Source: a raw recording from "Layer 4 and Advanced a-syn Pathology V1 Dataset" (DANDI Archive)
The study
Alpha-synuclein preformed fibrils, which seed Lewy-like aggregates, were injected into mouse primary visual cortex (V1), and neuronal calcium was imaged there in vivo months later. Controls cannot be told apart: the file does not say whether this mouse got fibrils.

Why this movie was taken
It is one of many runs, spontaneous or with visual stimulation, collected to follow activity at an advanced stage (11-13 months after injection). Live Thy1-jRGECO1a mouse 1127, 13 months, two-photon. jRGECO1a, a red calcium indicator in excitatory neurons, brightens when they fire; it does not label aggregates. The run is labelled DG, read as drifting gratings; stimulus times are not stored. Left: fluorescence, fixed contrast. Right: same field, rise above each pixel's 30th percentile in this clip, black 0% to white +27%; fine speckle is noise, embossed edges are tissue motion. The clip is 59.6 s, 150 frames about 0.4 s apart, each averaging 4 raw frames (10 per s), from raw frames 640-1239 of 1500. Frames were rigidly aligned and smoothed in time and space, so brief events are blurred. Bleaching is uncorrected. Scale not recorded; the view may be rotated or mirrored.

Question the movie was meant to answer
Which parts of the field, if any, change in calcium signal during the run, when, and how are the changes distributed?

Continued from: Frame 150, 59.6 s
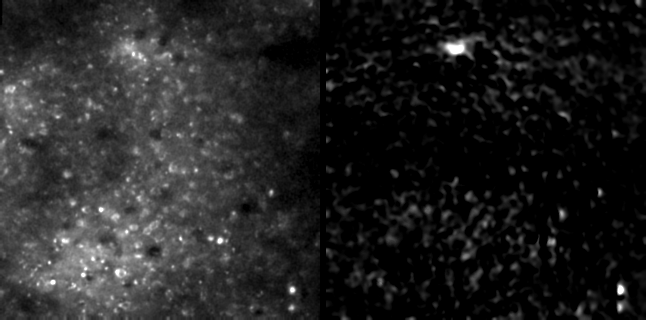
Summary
Excitatory neurons in this V1 field carry jRGECO1a, which brightens when spikes let calcium in and dims as calcium is cleared. The signal is mostly neuropil, in which many dendrites and axons are pooled. The centre starts 6-7% below baseline and refills by about 6.5 s. It then makes diffuse rises of about 6-10% near 12, 17, 20, 29-30 and 37-38 s, with smaller ones later. The upper neuropil rises to about 8% at 13-17 s and more weakly at 26-27 s; both dip 7-8% below baseline at 34-36 s. These changes remain when the small residual shift is allowed for, so sideways motion is not their main cause. In most of the large ones, though, steady puncta brighten or dim by as large a fraction as the neuropil around them, or larger, so changing blood above the plane or focus probably contributes much. Two local events look more like activity: a compact spot on the flank opposite the vessel, up about 15% at 32.8-33.2 s and then decaying, and a compact upper spot that rises about 40% between 58.8 and 59.6 s while puncta beside it stay unchanged, probably a cell or its processes firing.

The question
Partly answered. Four kinds of change are visible. Diffuse rises and dips recur in fixed central and upper territories. A weaker brightening, about 1% from peak to trough, recurs across much of the field every 4 s, most strongly at the centre and vessel-side flank. Two compact spots rise, one complete and one cut off by the end. Puncta drift slowly: the bright pair loses about 15% over the minute and the lower-edge pair gains about as much, as slow depth drift would produce. The 4 s rhythm is also present in another run labelled gratings from this mouse and, much more strongly, in one from another mouse; it was not clear in a third mouse's run and absent from two spontaneous runs. It is therefore probably paced by the stimulus. Neuropil is known to respond reliably to gratings (PMC5519560), but stimulus-linked blood changes also alter two-photon signals (PMC12119086), so its calcium origin is unproven. Without stimulus times no orientation or onset can be assigned, and any effect of fibrils cannot be judged.

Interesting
1. The field brightens at close to 4 s intervals (for example 6.0, 10.0, 14.0, 17.6, 21.6, 25.6, 29.6, 37.6, 41.6 and 46.0 s). It could be a grating-driven calcium response in pooled dendrites and axons, or a blood-flow response to the same stimulus. Fairly sure of the rhythm, unsure of its carrier. Test: align to stimulus records, and repeat with a calcium-insensitive fluorophore.

2. Fixed central and upper territories rise and dip with their puncta. Vessels above the plane could dim and clear the light there, or focus could shift locally; shared input may add to it. Moderately sure that an optical part exists. Test: intravascular dye, a surface vessel map and z-stacks. The puncta themselves could be indicator in lysosomes, as known in these mouse lines (PMC6181368), or lipofuscin; LAMP1 staining and emission spectra would tell.

3. Distinct cell-like transients are rare: one complete at about 33 s and one strong rise at 59.6 s. This could mean sparse firing, a plane with few labelled somata, or events blurred by averaging. Low confidence in any one. Test: examine unaveraged frames beyond 1239 for a decay, image neighbouring depths, and compare with known control animals.

